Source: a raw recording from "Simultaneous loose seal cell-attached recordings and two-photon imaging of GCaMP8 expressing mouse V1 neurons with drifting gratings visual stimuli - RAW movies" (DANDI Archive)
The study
The authors tested jGCaMP8 and other calcium sensors in layer 2/3 neurons of primary visual cortex in lightly anaesthetised mice, combining two-photon imaging with a loose-seal pipette recording of one neuron, to ask how quickly and reliably fluorescence reports action potentials.

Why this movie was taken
It is one of many such recordings, not chosen for what it shows. Neurons express jGCaMP8f from an AAV (synapsin promoter); it brightens as calcium rises with firing. Depth about 150 µm; pixels 0.39 µm. Top panel: fluorescence. Bottom panel: dF/F of the same field against each pixel's 25th percentile, black -13.2% to white +109%. The recorded putative pyramidal neuron lies about 21% from the left and 65% from the top of each panel. Clip 0-32.8 s, 201 frames, each averaging 20 raw frames (122 Hz), about 0.16 s, so faster changes are blurred; no motion or bleaching correction. Full-field gratings (1 Hz): 270° 0-0.9 s, 180° 2.9-4.9, 360° 6.9-8.9, 360° 10.9-12.9, 270° 14.9-16.9, 90° 18.9-20.9, 180° 22.9-24.9, 135° 26.9-28.9, 270° 30.9-32.8. Pipette-recorded spikes (count): 11.3-11.5 s (2), 12.7 (3), 17.6 (1), 21.0 (1), 21.8 (2), 22.5 (1), 26.1 (3), 30.5 (1).

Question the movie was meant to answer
Does fluorescence in the recorded neuron, other cell bodies or neuropil change with its spikes or the gratings, and when and where?

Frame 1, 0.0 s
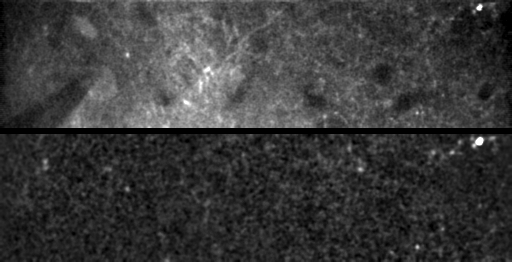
The tissue here is layer 2/3 of visual cortex: a few labelled cell bodies in a dense felt of dendrites, axons and synapses, the neuropil. When a neuron spikes, voltage-gated channels let calcium in; jGCaMP8f binds it and brightens within milliseconds, then fades as the calcium is pumped out and buffered. Synaptic input can also raise calcium locally in dendrites and spines. The gratings test which compartments respond to visual drive, while the pipette gives the true spike times of one cell.

That recorded neuron is the pale soma at the end of the dark, tapering shadow, probably the pipette itself. Another soma lies above it, and bright branching processes cross the neuropil nearby. The dark round gaps are probably vessels in cross-section, unlabelled cells, or quiet labelled cells whose resting fluorescence is lower than the neuropil around them.

A 270° grating is on, yet the recorded soma stays at its baseline in dF/F, in keeping with its silence on the pipette until 11.3 s. Most neuropil is equally quiet. The exception is a compact structure near the far upper edge, already saturating dF/F, with smaller raised spots strung beside it. These could be varicosities or spines of one active process, but a single frame cannot link them to the grating.

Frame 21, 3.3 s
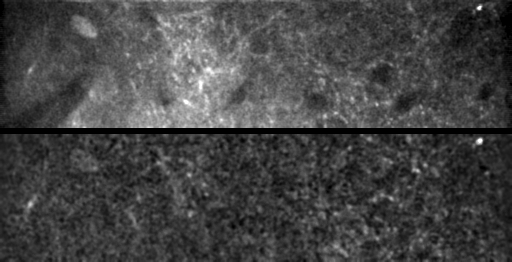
The visual drive has now reached this patch of cortex: 0.4 s into the 180° grating, calcium is up across much of the neuropil. Puncta and short stretches of process brighten together, most densely on the side far from the pipette, with others in the felt and a streak beside the pipette. This is probably the summed activity of many axons and dendrites, since a grating recruits inputs with varied tuning.

The first 270° grating had already been followed by a smaller, briefer neuropil rise, at 0.7-0.8 s. With it, one long oblique dendrite in the central felt lights up along its length, by about 29% at 0.8 s, and is dark again by about 1.1 s; it glows faintly once more at 1.8 s, in the blank. The image is steady, so this is probably a calcium transient shared along the dendrite.

The unrecorded soma above the pipette now rises by about 24%, suggesting it fired. The recorded soma gains only a few percent, less than the neuropil beside it, in keeping with its spike silence.

The compact far-edge structure stays bright after the first grating ends and shrinks in dF/F from about 2.5 s, before the neuropil rises, so its calcium does not follow the stimulus in any simple way.

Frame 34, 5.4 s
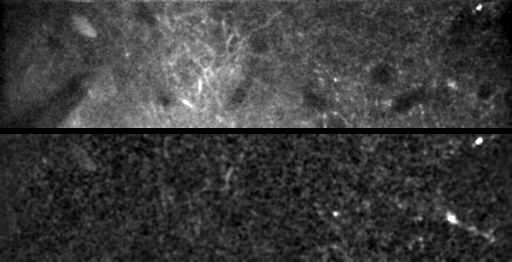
The visually driven activity peaked and is now fading. The unrecorded soma above the pipette brightened evenly across its cell body, reaching about 54% at 3.9 s, 1 s into the 180° grating. It then fell through 30% at 4.8 s to about 17% now, 0.5 s after the grating ended, while the nearby neuropil came down faster. That probably reflects a burst of spikes followed by slow calcium clearance, perhaps with some continued firing, though no pipette confirms it. The tissue was displaced by about half a micrometre at 3.4-3.6 s and blurred; the soma dimmed during that shift and brightened as the tissue came back, but its rise had begun before the shift, at 3.3 s. Puncta on the side far from the pipette stayed active through the grating and have mostly quietened. The recorded soma showed no rise of its own, again matching its silence.

A different event follows stimulus offset: from 5.2 s a compact swelling and the thin process running from it toward the far edge are near the top of the dF/F range. This is probably a spontaneous calcium rise in one dendrite or axon. A small residual displacement is still relaxing, but the neurite was not visible when the tissue was displaced as much or more, at 3.4-3.6 and 4.6-5.1 s. The far-edge structure dimmed over the displaced period and has returned, so displacement may account for part of that dip.

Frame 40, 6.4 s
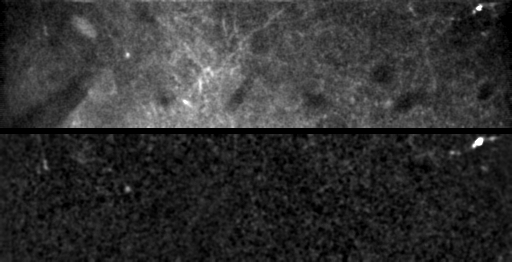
The visual response has drained away, and 1.5 s after the grating the neuropil is back to a quiet baseline. The unrecorded soma above the pipette is losing the last of its elevation, from about 17% at 5.4 s to 9% now. That tail outlasts the neuropil's; work on jGCaMP8f reports that its responses slow with use [PMC12045362], so a strong burst could leave such a tail without further spikes. The recorded soma stays flat, matching its spike silence.

The swelling and its process near the far edge stay bright at 5.6 s, dim together by 5.7 s and are gone by 5.9 s. A fall within about 0.3 s, along the whole length and in place, fits a brief calcium transient clearing from one neurite.

As it fades, beads beside the upper far-edge structure, a spot above the recorded cell and a short process beyond the unrecorded soma brighten together within two or three frames, then weaken more slowly. They are scattered over more than 130 µm, while the fine structure of the tissue has settled and no longer shifts. Shared firing is therefore more likely than a change of depth: they could be boutons of one axon crossing the field, or of several that fire together.

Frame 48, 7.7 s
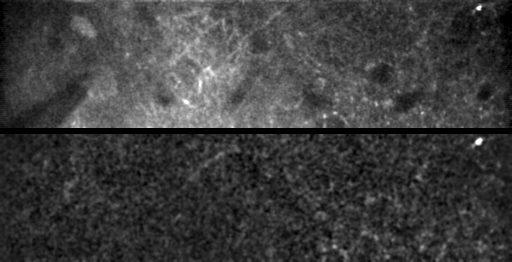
The second grating-linked rise is building in the neuropil, but more slowly and locally than the first. For the first 0.3 s of the 360° grating, the tissue stays at baseline. Faint puncta appear at 7.2 s, and by 7.5-7.7 s they and short stretches of process brighten on the side far from the pipette. Boutons or dendrites driven by the stimulus would do this.

By 7.7 s an oblique dendrite in the central felt also emerges in dF/F, to about 21%, on the path of the dendrite that flashed at 0.8 s, and a streak appears below the unrecorded soma. The surrounding branches have not moved or changed sharpness, so these are probably calcium rises in the processes themselves. The dendrite's two clearest rises both came about 0.8 s after a grating began, but the directions differed and it also glowed faintly in a blank, so a visual link is only a possibility.

The recorded soma stays flat, matching its spike silence. The unrecorded soma shows no clear response yet, though its earlier one peaked about 1 s after onset. The beads beside the far-edge structure and the spot above the recorded cell had mostly faded by 7.1 s, before this rise.

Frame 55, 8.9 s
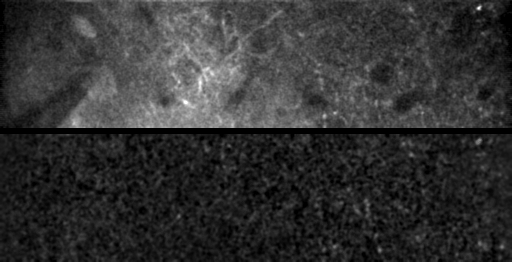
The neuropil's response to the 360° grating comes in two weak waves rather than a steady build-up. Calcium on the side far from the pipette peaks at 7.7 s, falls back at 8.0 s, peaks again at 8.4-8.5 s near the dark cells, then is gone by 8.9 s as the grating ends. The peaks are about 0.7 s apart, shorter than the 1 s cycle of the grating, so locking to the cycle is not established; the network may simply be active in bouts.

At 7.9 s the oblique dendrite in the central felt reaches about 30% along its length, together with a side branch, and is back near baseline at 8.0 s. The rest of the felt holds its place and sharpness, so this is probably a brief calcium transient filling one dendritic stretch, as a back-propagating spike or local dendritic event could produce. A separate spot beyond the felt lasts about two frames, probably a bouton or spine transient.

The unrecorded soma shows no clear rise throughout this grating, unlike at 180°. That hints at direction selectivity, but from single trials. The recorded soma stays flat, matching its spike silence. The far-edge structure fades gradually through the grating to below half of its range by 8.5 s.

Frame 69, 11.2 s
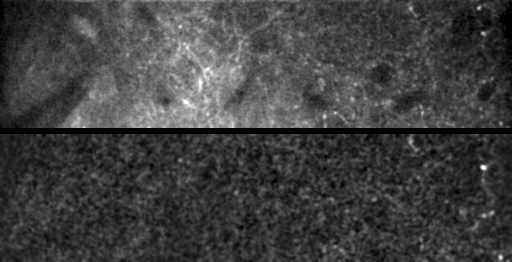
The tissue rests through the blank interval, then becomes active around the onset of the second 360° grating, though not clearly because of it. From 9.2 to 10.7 s the neuropil holds near baseline apart from faint puncta and a small, field-wide lift at about 10 s, and the compact far-edge structure has faded in dF/F by 9.7 s.

A spot just below that structure, with fainter ones beyond it, appears at 10.8 s, slightly before the grating. By 11.2 s the spot nears the top of the dF/F range, beads trail from it along the tissue edge, and a separate swelling with a short process brightens nearby. The tissue is steady in place and depth, so a neurite with active varicosities is the likeliest reading, and its start before the grating points to spontaneous activity. The diffuse lift elsewhere, about 10% by 11.2 s, is probably the neuropil response beginning.

The recorded soma has risen only with that lift and no more than the neuropil beside it, as expected because its first spikes begin at 11.3 s. The unrecorded soma also shows no rise of its own.

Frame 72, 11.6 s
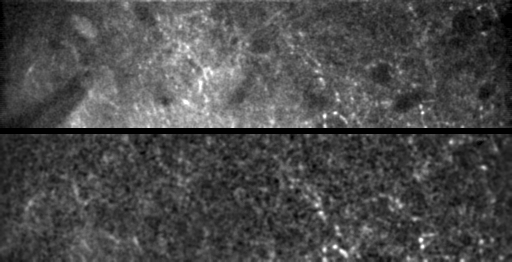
The 360° grating now drives a strong local response. From about 0.4 s after onset, beads along an oblique process, an arch at the near edge and a process curving around a dark cell rise together, and they strengthen through 11.6 s as the neuropil on that side reaches about 20%. The arch and its beads were already faintly visible at 11.2 s and brighten in place, which favours calcium entry, probably into axonal boutons or dendritic spines firing or receiving input together. Puncta on that side also rose during the first 360° grating, which supports a stimulus link. Meanwhile the earlier swelling fades and the far-edge spot dims by 11.6 s, so those are separate.

The recorded neuron fires two spikes at 11.3-11.5 s. Its soma brightens by about 15%, but so does the neuropil beside it, so no response of its own can be separated. At 11.6 s a thin process above the pipette and a diffuse patch beside its shaft also brighten, by about 46% and 34%. The pipette's shadow and the tissue around it do not move, so these probably belong to another, slightly out-of-focus neuron lying against the pipette. The unrecorded soma rises no more than its surroundings.

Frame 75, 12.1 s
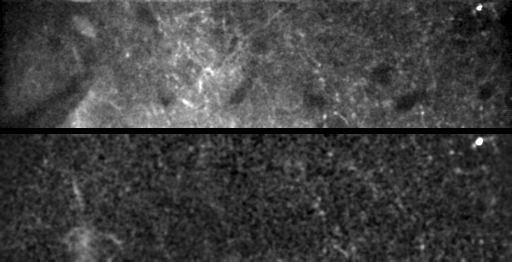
The 360° response is subsiding while the grating is still on. Beads on the oblique process and the arch at the near edge stay bright through 11.8 s, weaken at 12.0 s and are close to baseline by 12.1 s. They dim in place while the tissue holds steady, so calcium is probably being cleared as drive falls. The first 360° grating also gave its first wave about 0.7-0.8 s after onset, which fits.

As that fades, a neuron lying against the pipette becomes clear. A soma-sized patch beside the shaft reaches about 40%, with a process rising from it across the pipette tip and another leaving on the far side. The pipette's shadow stays put, so this is probably calcium filling a cell body and its dendrites, slightly out of focus.

At the same moment a compact structure at the far upper edge, probably the one seen at 0 s, saturates dF/F within one frame, and the spot above the recorded cell, about 130 µm away, jumps with it. A depth change would have altered the tissue between, which it does not, so joint firing of boutons, perhaps on one axon, is likelier. The recorded soma shows no rise of its own and no new spikes; the unrecorded soma stays near baseline.

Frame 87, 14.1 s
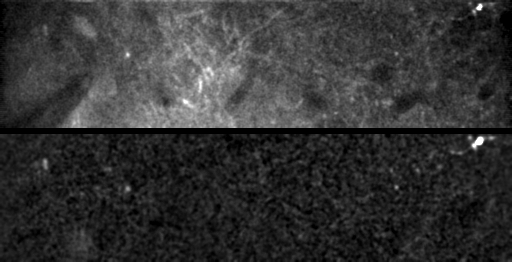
The recorded neuron's spikes now show, faintly. It fires three at 12.7 s, and by 12.8 s its soma is up about 17%, against 4% just before. The neuropil beside it rises too, but the soma exceeds what that predicts at 12.8 and 13.0 s, so a small somatic transient is likely.

A quiet neuron just beyond the central felt also becomes active, probably by firing a burst. Its whole soma rises from about 10% at 12.1 s to 38% at 12.3 s and 59% at 12.8 s, late in the 360° grating, halves by 13.0 s, and fades over the next second. At rest this cell was one of the dark round gaps, so some gaps are labelled cells with low resting calcium. It did not respond to the first 360° grating, so its drive is unreliable or not visual. Beads around a dark cell brighten at 12.8 s, then fade after offset.

The neuron against the pipette fires again after offset: soma and both processes rise to about 45-60% in one frame at 13.4 s. The processes are dark by about 13.9 s while the soma decays more slowly, as expected of dendrites with a large surface for their volume. From 13.5 s the far-edge structure, its beads and the spots near both somata brighten together again, with the tissue steady, which favours joint firing.

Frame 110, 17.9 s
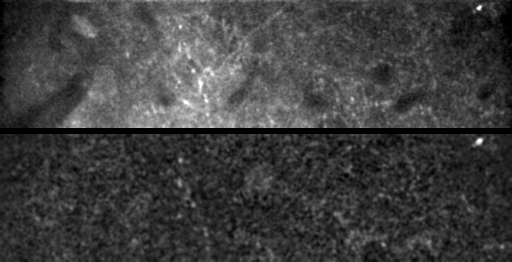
The 270° grating barely engages this patch of cortex. The neuropil gives only two small lifts, near 15.7 and 16.6 s, no larger than lifts seen in blanks, and both somata stay flat, so its inputs are probably weakly driven by this direction. The first 270° grating was followed by a similarly modest lift.

Activity instead appears about 1 s after offset. From 17.7 s, and clearly by 17.9 s, puncta brighten around the dark cells on the side far from the pipette, a row of beads lights up through the central felt, and a faint soma-sized disc rises by about 20% beyond it, at the position of the neuron that was active at 12.5 s. This looks like spontaneous network activity. At least two beads were already visible and the tissue is steady, favouring calcium in one neurite.

The far-edge structure's beaded process is lit before onset, at 14.8 s, and gone by 16.1 s, while the spots near the somata wane with it; the structure itself falls to about 30% by 17.5 s, then climbs back as the network activates. Calcium declining in a shared source would do this without any movement.

The recorded neuron spikes once at 17.6 s. Its soma shows nothing beyond the neuropil from 17.5 to 17.9 s, so one spike is probably too small to see at this averaging.

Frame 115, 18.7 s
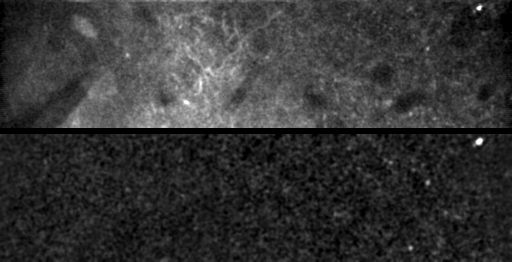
The spontaneous activity after the 270° grating dies away, leaving the neuropil near baseline just before the 90° grating at 18.9 s. The beads through the central felt weaken by 18.2 s. The soma-sized disc of the neuron beyond the felt falls from about 20% at 17.9 s to 6% at 18.4 s, which fits a small calcium transient being cleared, though it is too weak to confirm spiking.

Near the dark cells, a short oblique process is clearest at 18.0 s. By 18.2 s only a compact spot at one end is bright, and it fades almost completely by 18.7 s. Since the tissue holds its place and depth, this is probably calcium outlasting the rise in one bouton or spine. A separate bead on that side appears from 18.5 s, as the rest goes quiet.

The far-edge structure stays near saturation throughout; with so fast a sensor, that probably requires repeated calcium entry. Both somata remain flat, matching the recorded cell's silence here.

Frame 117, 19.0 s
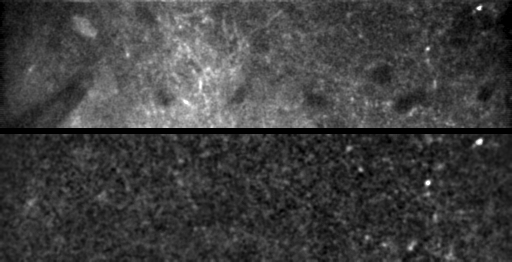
Scattered neurites are becoming brighter around the start of the 90° grating, but this is not yet a convincing visual response. A bead on the side far from the pipette is already raised from 18.5 s, before onset, and strengthens at 18.9 and 19.0 s. By 19.0 s a fainter spot and a short stretch of process line up below it, and puncta multiply around the nearest dark cell. One axon or dendrite with several active varicosities could look like this, with the bead's calcium rise starting spontaneously. Only about 0.1 s of grating has passed, whereas earlier responses became visible after 0.2-0.4 s.

The general neuropil is also lifting, from about 2% at 18.7 s to 10% at 19.0 s. Branches in the felt keep their position and depth, so this is activity rather than movement, possibly a spontaneous rise that the grating then meets.

The recorded soma shows no clear rise, matching its silence until 21.0 s, and neither does the unrecorded soma beyond its surroundings. The far-edge structure remains bright but is no longer fully saturated, at about 70% of baseline.

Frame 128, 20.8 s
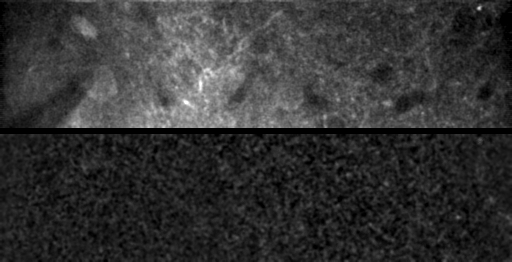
The 90° grating does recruit the neuropil, but weakly and briefly. The lift present at onset strengthens to about 13% by 19.4-19.7 s, with scattered puncta across the field. It persists through 20.2 s, then falls to baseline by 20.8 s with the grating still on. Many weakly driven axons and dendrites, followed by adaptation or inhibition, could produce this.

Different neurites peak at different times. The bead that led at 19.0 s has fallen to about a third of its peak by 19.4 s, so it was probably not part of this response. A short, beaded oblique process beyond the central felt lights up at 19.7 s, lingers at 20.0 s and is gone by 20.2 s. A pair of beads within the felt lasts from 19.4 to about 20.3 s. The surrounding branches hold their place, so local calcium entry is likely in both.

The unrecorded soma rises slightly, to about 25% at 20.2 s, and at 20.3 s it still stands out as a faint disc after the neuropil around it has dropped. It may have fired a little late in the grating, far less than at 3.9 s. The recorded soma follows its neuropil only, consistent with its silence until 21.0 s. The far-edge structure loses its dF/F signal gradually by 20.8 s.

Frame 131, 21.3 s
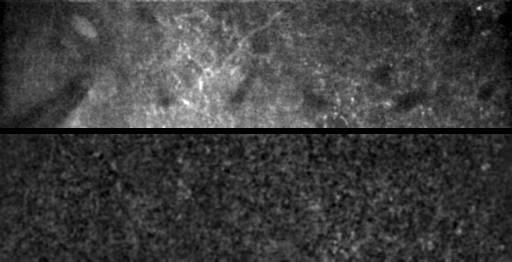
A dendrite in the central felt flashes at 21.2 s, just after the 90° grating ends. It and a short side branch rise together in dF/F for a single frame of 0.16 s, then return to baseline by 21.3 s. The main process was already visible at 20.8 and 21.0 s and its neighbours hold their place and depth, so this is probably a brief dendritic calcium transient, perhaps from a back-propagating spike or a local dendritic event. It resembles the flash at 7.9 s but runs along a different process.

By 21.3 s, about 0.4 s after offset, puncta and the near-edge arch brighten around the dark cells far from the pipette. Several were faintly visible beforehand, favouring renewed calcium entry in boutons or spines, either spontaneous or an off-response.

The recorded neuron spikes once at 21.0 s without a somatic rise. The flashing process cannot be traced to it, so their close timing does not establish a link. The unrecorded soma stays flat.

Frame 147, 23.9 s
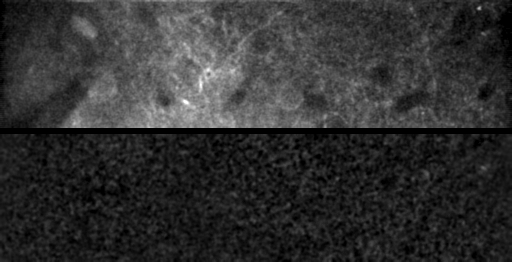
A spontaneous event lights one beaded neurite before the 180° grating starts. The puncta around the dark cells have faded by 21.8 s and the tissue is still quiet at 22.1 s. From 22.5 s, most strongly at 22.6 s, a row of swellings beyond the upper central felt brightens, with a neuropil lift of about 10%. By 23.1 s, only a dim stretch remains in place, and it is gone by 23.5 s. This is the neurite that lit at 19.7 s, during the 90° grating, so the same process is active both with and without a stimulus. The tissue is steady, so calcium entering and clearing from an axon's boutons or a dendrite is the likely cause.

The recorded neuron's spike at 22.5 s could belong to the same network event, but its soma shows no rise beyond the neuropil, nor after the pair at 21.8 s.

During the grating, a spot below the far-edge structure and a short process near the edge are bright at 23.1-23.5 s, then fade by 23.9 s. The broader neuropil, still raised at onset, falls below its earlier level by 23.9 s, and the unrecorded soma stays near its surroundings, unlike the first 180° trial. Its strong response there was therefore not reliable, which weakens my hint of direction selectivity.

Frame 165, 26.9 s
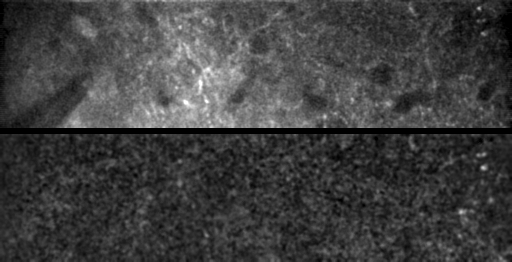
The recorded neuron now gives its clearest response. After three spikes at 26.1 s, its whole soma brightens at 26.2 s, by about 9% while the neuropil around it stays at baseline, and it is nearly back by 26.4 s. No other cell does this in that frame and the tissue is steady, so this is the somatic calcium transient of the burst, brief as expected of so fast a sensor and diluted by averaging.

Around it, the cortex stays quiet through the rest of the 180° grating and much of the blank; this second trial recruits far less neuropil than the first. At offset, 24.9 s, a short forked stretch at the bright branch point in the central felt rises weakly; at 25.3 s it flashes to about 31%, and it has mostly gone by 25.4 s. A brief dendritic calcium transient would do this.

A cell body cut by the near edge, on the side far from the pipette, brightens as a diffuse patch at 25.8-25.9 s and again, to about 26%, at 26.6-26.7 s, probably firing spontaneously. From 26.6 s the neuropil lifts too, reaching about 10% by 26.9 s with the far-edge beads and a cluster below them. That began before the 135° grating, so it is probably spontaneous.

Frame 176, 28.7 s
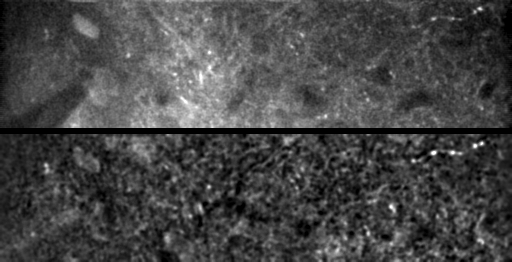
Late in the 135° grating, a thin beaded neurite near the far upper edge becomes the strongest signal. Its path shows only faint patches at 27.9-28.0 s; at 28.2 s its swellings saturate dF/F together within one frame, and at 28.7 s the outer pair is weaker while the inner end is brighter. The spots near both somata jump in the same frame. Calcium entering an axon's boutons would do this.

The tissue is also moving now. From 27.6 s it slides gradually, by up to about half a micrometre sideways and also in depth, and by 28.4-28.7 s bright and dark streaks pair up across the felt, as displaced branches produce. That slow slide does not explain a one-frame onset, but it may expose more of the beaded thread. The unrecorded soma rises modestly from 28.0 s in step with the slide, and its outline sharpens, so firing is not established.

A spot beside a dark cell builds from 27.9 s, about 1 s after onset, a possible local response, though displacement could bring it into view. The neuropil was already lifted before the grating and rises no further before the movement starts, so general recruitment is unconvincing. The recorded soma shows no clear rise, matching its silence.

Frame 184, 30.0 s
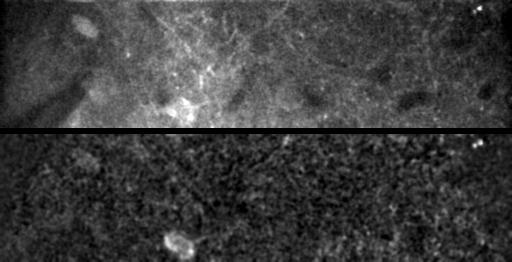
A previously inconspicuous neuron at the near edge of the central felt now switches on, probably by firing a burst. Through 29.5 s it shows only an outline, of about 20%. By 29.8 s, about 0.9 s after the 135° grating ended, its soma and short processes stand out strongly, and they reach about 54% at 30.0 s. The soma's rim is brighter than its centre, as expected if jGCaMP8f is largely excluded from the nucleus, and a thin process beside it rises too, suggesting calcium entry in soma and dendrite together. The timing suggests spontaneous firing, or possibly a late off-response.

The depth shift is reversing over the same frames: the paired streaks and scattered puncta weaken, and the far-edge beaded neurite fades, leaving a bright pair at its outer end. The outline seen earlier probably came with the shift, so the return should have dimmed this soma; instead it brightened, which favours calcium.

The unrecorded soma's modest rise wanes as the tissue comes back, so focus remains its likely cause. The recorded soma brightens slightly only while the tissue is displaced, with no clear sustained rise, matching its silence until 30.5 s.

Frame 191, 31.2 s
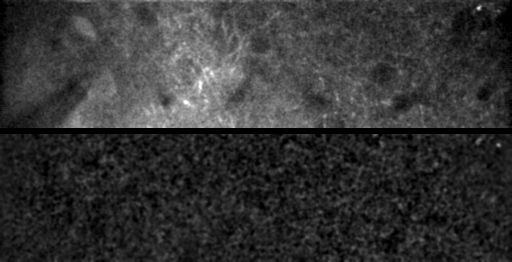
The neuron at the near edge of the central felt ends its probable burst and clears its calcium quickly. Its soma and side process are bright at 30.0 s, only a faint disc remains at 30.2 s, and a trace at 30.3 s has gone by 30.5 s. The nearby branch point and dark cells stay in view, so extrusion and buffering, followed promptly by jGCaMP8f, explain this better than defocus.

The recorded neuron spikes once at 30.5 s. Its soma is up by about 8% in that frame, only slightly more than its neuropil and within the range of noise, and shows nothing at 30.7-30.8 s, so a single spike is not reliably visible here.

At 30.7 s, just before the 270° grating, the cell body cut by the near edge, far from the pipette, brightens to about 31% as a diffuse patch and fades by 31.0 s. It is the cell that rose at 25.8 and 26.6 s, again outside any grating, so it is probably firing spontaneously. Scattered puncta and a neuropil lift of about 10% accompany it, with the tissue steady, as in a brief network event. A bead pair in the far neuropil strengthens by 31.0 s, then disappears. At 31.2 s, about 0.3 s into the grating, the neuropil and both somata are quiet, but a response could still follow. The far-edge structure has dimmed.

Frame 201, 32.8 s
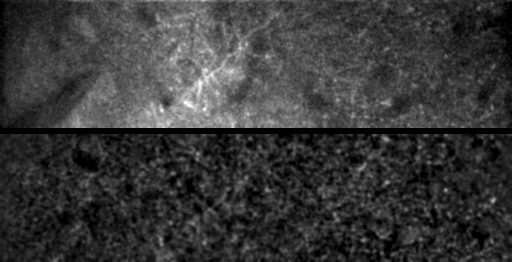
The third 270° grating evokes at most a weak, brief response. Puncta on the side far from the pipette brighten at 31.5 s, about 0.6 s after onset, and mostly fade by 31.7 s. A few boutons or spines may have been driven, but the tissue is moving here. The unrecorded soma drops below its own baseline from 31.5 s onward. Falling calcium is an unlikely cause, since a quiet neuron's calcium is already low, so the cell has probably slid partly out of focus. The far-edge structure disappears by 32.0 s, and a long oblique dendrite emerges by 32.8 s with little dF/F rise, both fitting a depth shift.

A short dendritic segment flashes at 32.5 s and fades by 32.8 s. It was already visible, so brief calcium entry is possible, though focus may contribute.

The recorded soma stays flat, matching its silence. Across the clip, of its 14 spikes only the two triplets gave a somatic rise above the neuropil, clear after 26.1 s and smaller after 12.7 s. Single spikes and pairs did not, probably because their small, fast transients were lost to averaging, noise and neuropil activity.

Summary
In layer 2/3, spikes and synaptic input let calcium into somata, dendrites and boutons; jGCaMP8f brightens, then fades as calcium is cleared. Here most cells stayed quiet while neurites and a few somata flickered. Neuropil rose by up to about 20% during the first 180° grating (from 3.3 s) and the second 360° grating (11.3-11.8 s), less for 90° (19.4-20.2 s), and little for 270° or the second 180° trial. The recorded soma brightened briefly after its spike triplets (12.8, 26.2 s). Other somata rose and fell in place: the unrecorded cell (3.3-5.4 s), a neuron that was a dark gap at rest (12.3-13.6 s, weakly 17.9 s), one against the pipette with its dendrites (11.6-12.3, 13.4-13.9 s), one cut by the near edge (25.8, 26.6, 30.7 s) and one by the felt (29.8-30.2 s). Single dendrites flashed for a frame or two (0.8, 7.9, 21.2, 25.3 s). Tissue shifted at 3.4-3.6 s, with a small remnant to 5.3 s, at 27.6-30.2 s and after 31.2 s; elsewhere it was steady.

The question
The movie answers this partly. For the recorded neuron, three spikes at 26.1 s gave a clear whole-soma rise of about 9% at 26.2 s over flat neuropil, nearly gone by 26.4 s. Three at 12.7 s gave about 17% at 12.8 s, of which only part exceeded the neuropil. Single spikes and pairs could not be separated from noise and neuropil at this averaging. The unrecorded soma rose to 54% during the first 180° grating but not the second, and slightly during 90°. The other somata were not reliably tied to gratings. Neuropil rose during some gratings, best at 3.3 and 11.5 s, but inconsistently across repeats, and lifts of about 10% also came in blanks (17.9, 22.5, 26.7, 30.8 s). Few repeats prevent conclusions about tuning.

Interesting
First, neurons dim or invisible at rest became bright for about a second or less (12.3, 13.4, 29.8 s). Sparse burst firing from a low baseline could explain this, so such cells may be missed when cells are chosen by resting brightness. I am fairly confident of the calcium rise, less so of bursting. Pipette recordings from such cells would test it.

Second, spots more than 130 µm apart (the far-edge structure, its beads and spots near the somata) repeatedly brightened together (5.9, 12.1, 13.5, 17.9, 28.2 s), abruptly and then fading slowly, mostly in steady tissue. One long axon or co-active axons could explain it; confidence is moderate. Sparse labelling to trace the axon, with a calcium-insensitive red marker to exclude movement, would test it.

Third, long stretches of dendrite flashed as a unit for one or two frames (0.8, 7.9, 21.2 s). These could be back-propagating spikes or local dendritic events; I am fairly confident they are calcium, not of which kind. Faster imaging of one sparsely labelled cell, with its soma recorded, would distinguish them.

